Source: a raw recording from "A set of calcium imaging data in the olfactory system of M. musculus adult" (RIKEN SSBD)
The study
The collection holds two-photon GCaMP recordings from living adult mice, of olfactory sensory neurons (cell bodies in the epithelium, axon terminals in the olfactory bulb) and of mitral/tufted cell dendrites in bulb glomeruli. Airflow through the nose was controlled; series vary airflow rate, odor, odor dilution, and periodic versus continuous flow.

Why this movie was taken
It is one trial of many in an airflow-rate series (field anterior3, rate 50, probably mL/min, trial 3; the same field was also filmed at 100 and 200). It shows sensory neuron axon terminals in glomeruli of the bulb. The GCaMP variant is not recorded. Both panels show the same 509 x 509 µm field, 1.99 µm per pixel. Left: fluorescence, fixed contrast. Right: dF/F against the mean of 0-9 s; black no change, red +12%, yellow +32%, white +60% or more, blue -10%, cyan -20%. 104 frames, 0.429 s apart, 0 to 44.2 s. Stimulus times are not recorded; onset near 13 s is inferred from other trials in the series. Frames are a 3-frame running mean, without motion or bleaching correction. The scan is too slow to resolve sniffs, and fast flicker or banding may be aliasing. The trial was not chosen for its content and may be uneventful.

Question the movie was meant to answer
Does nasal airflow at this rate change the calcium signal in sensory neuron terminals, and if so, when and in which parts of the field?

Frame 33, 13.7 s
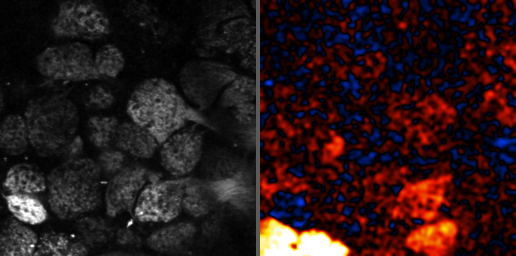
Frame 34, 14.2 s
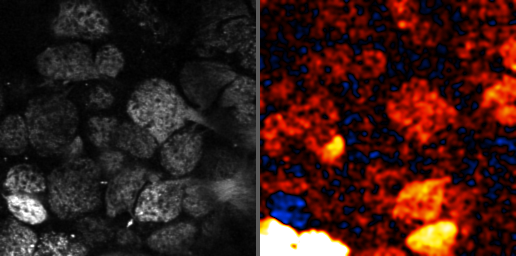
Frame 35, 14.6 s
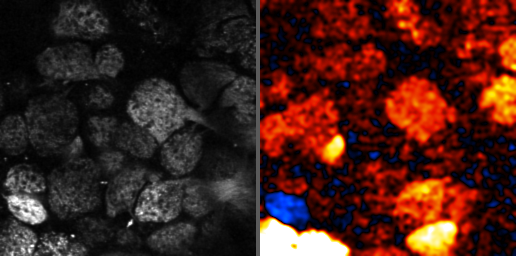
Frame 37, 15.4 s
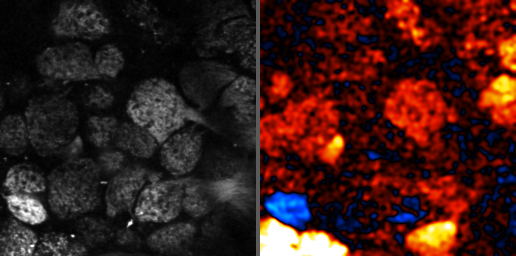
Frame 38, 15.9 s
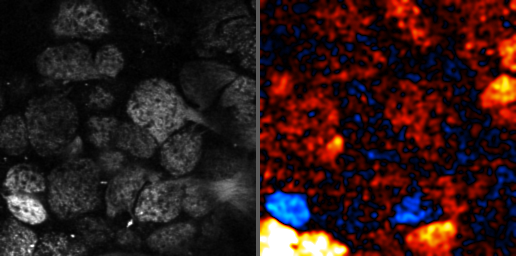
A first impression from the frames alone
Airflow lowers terminal calcium in one glomerulus that it never excites. Frames: calcium starts to dip at 13.7 s, while neighbours rise. The loss then fills the whole glomerulus up to its border, nears 20% below baseline by 16.7 s and holds until about 24 s. No gain precedes it, so it is not an aftereffect of excitation. Notes: single trials of this field at 100 and 200 show the same glomerulus suppressed. Established knowledge: sensory neurons fire spontaneously at rates that depend on the receptor, and GABA-B and dopamine D2 receptors can reduce calcium entry at these terminals. Inference: either airflow removes tonic firing in one receptor type, for example by washing out a resident ligand or reducing basal receptor activity, or bulb interneurons inhibit these terminals. The glomerulus touches the most excited neighbours, which makes lateral inhibition tempting. However, the pair's upper neighbour and other adjoining glomeruli are not lowered as strongly, and presynaptic inhibition is reported as mostly intraglomerular. High resting fluorescence fits tonic calcium but also fits simply more indicator.

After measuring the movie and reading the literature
Nasal airflow quiets one smell-input cluster
When air flows through a mouse's nose, one bright cluster of smell-nerve endings, of 25 examined, loses about a fifth to a third of its calcium signal for about ten seconds without a detected rise first, in all three trials viewed; the cause is untested.

What is untested comes first. No cell bodies, drug block, calcium-insensitive label, filtered air or no-flow trial were available, so the cause of this signal is inference. The evidence is one glomerulus in one field, in three trials.

The observation itself holds. Sensory neurons with the same odorant receptor converge on one glomerulus, and many here are excited by airflow at about 13-14 s. Of 25 glomerular regions measured, the brightest is the only one to fall by more than 10% with no detected gain first, in 3 of 3 trials. At rate 50 it loses 19.6%, 13 baseline SDs, and begins to recover at about 23.9 s. The loss fills the glomerulus and scales with local brightness; the image moves by at most 0.3 pixel and adjoining glomeruli barely change. The running mean can hide a brief gain or shift timing by about a frame, but cannot create a ten-second fall.

Several measurements narrow the claim. The dip is clear from about 14.2 s, not 13.7 s. Two other glomeruli also go below -10% in some trials, after excitation. The losses at 50, 100 and 200 (-20, -27, -33%) look graded, but the rate-100 trial has a field-wide fall; corrected by the nerve layer they are -22, -20 and -33%, so rate dependence is not established.

I favour reduced tonic firing in the sensory neurons (about 55%) over inhibition from neighbours within the bulb (about 30%). At rate 50 the loss persists while the excited neighbours decline, and there is no deeper loss on the side touching them. A smoothed flow-period model fits best in 3 of 3 trials. However, slowly filtered neighbour activity fits nearly as well at 100 and essentially equally at 200 (R2 0.983 against 0.987). The argument therefore rests mainly on one trial. Washout of a resident odor cannot be told from a direct effect of flow or air on the receptor.

The source paper, probably Iwata et al. 2017, could not be read, so whether it plots this glomerulus is unknown. The nearest paper opened, Short and Wachowiak 2019, found inhalation-linked suppression in 3 of 72 sensory-input glomeruli, reported that clean air alone can cause it, and proposed washout of odors from the animal's own nose. What remains new is a sustained version, about ten seconds long, at three flow rates, beside airflow-excited glomeruli. It is a clean new case of a known kind. Imaging the matching cell bodies, filtered air and GABA-B/D2 block would decide the cause.

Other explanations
1) Presynaptic inhibition (GABA-B/D2) driven by neighbours, about 30% (raised after). For: it touches the most excited pair, begins later than they do, and slow filtering of their signal explains 83-87% of variance at 50, up to 96% at 100 and 98% at 200. Against: poorer fit at 50; the gain needed from one corner glomerulus varies fourfold (0.4, 0.2, 0.1) while the other's is steady (0.3, 0.3, 0.2); no deeper loss on the near side, although excited-neighbour blur could hide a gradient; published GABA-B effect described as largely intraglomerular. 2) Focus or motion, about 2%: small shifts, texture kept, neighbours stable; a small depth change is not directly tested. 3) Bleaching: excluded as signal recovers. 4) Haemodynamics or local pH, about 8%: vascular absorption should not spare neighbours; no calcium-insensitive label to test it. 5) Missed brief excitation followed by undershoot, about 5%: frames are 0.43 s with a 3-frame mean; two other glomeruli do undershoot after excitation. 6) Data processing: running mean shifts timing by about a frame and can blunt brief gains but cannot make a ten-second fall. The right panel's -20% floor hides depth, and unsaturated left-panel pixels avoid it. Single-plane, not projected. Unsubtracted detector offset would understate the loss.

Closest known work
PMC6597857 (opened; Short and Wachowiak 2019) is nearest. Same: GCaMP in sensory axon terminals, inhalation-linked suppression in 3 of 72 glomeruli; its Discussion says clean air alone drives it in some sensory inputs, calls this a first report and proposes washout of nasal odors. Differs: brief 0.25 Hz inhalations. Left as new here: a roughly ten-second sustained fall, at three flow rates, in one glomerulus of one field beside airflow-excited ones. PMC8059884 (opened): inhalation sometimes lowers glamerular glutamate, attributed to clean air; glutamate reporter on mitral/tufted cells. PMC7335155 (opened; Zak 2020): inhibitory responses in sensory neurons, easier to detect in glomeruli than in cell bodies; odor, not airflow. PMC13116878 (opened): basal glomerular calcium depends on sensory firing and airflow; some glomeruli rose or fell during clean-air and odor manipulations. PMC3578271 (opened): odor-inhibited juxtaglomerular cells and an odor-induced decrease in one glomerulus, not terminal-specific. Inagaki et al. 2020 (cited; not opened): odor inhibition of sensory neurons in vivo. PMC5676773 (abstract only): Drosophila odors inhibit sensory neurons by lowering constitutive receptor activity.

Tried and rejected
Motion, defocus, bleaching and saturation as causes. Near-to-far gradient from the excited corner: none, in fact slightly deeper far away at 100 (-25.8, -27.5, -29.1%). Monotonic rate dependence: raw -20, -27, -33%, but the nerve-corrected values are not monotonic. My earlier claim that time course rules out neighbour-driven inhibition: weakened, since filtered neighbour signals fit nearly as well at 200. The fall seen just outside the border is probably blur from the bright glomerulus, as it fades within about 8 px. A block scan finds this glomerulus the lowest in all three trials, with the lower-middle one close behind at 50. Another rate-50 trial could not be opened; the last search was refused at the limit.

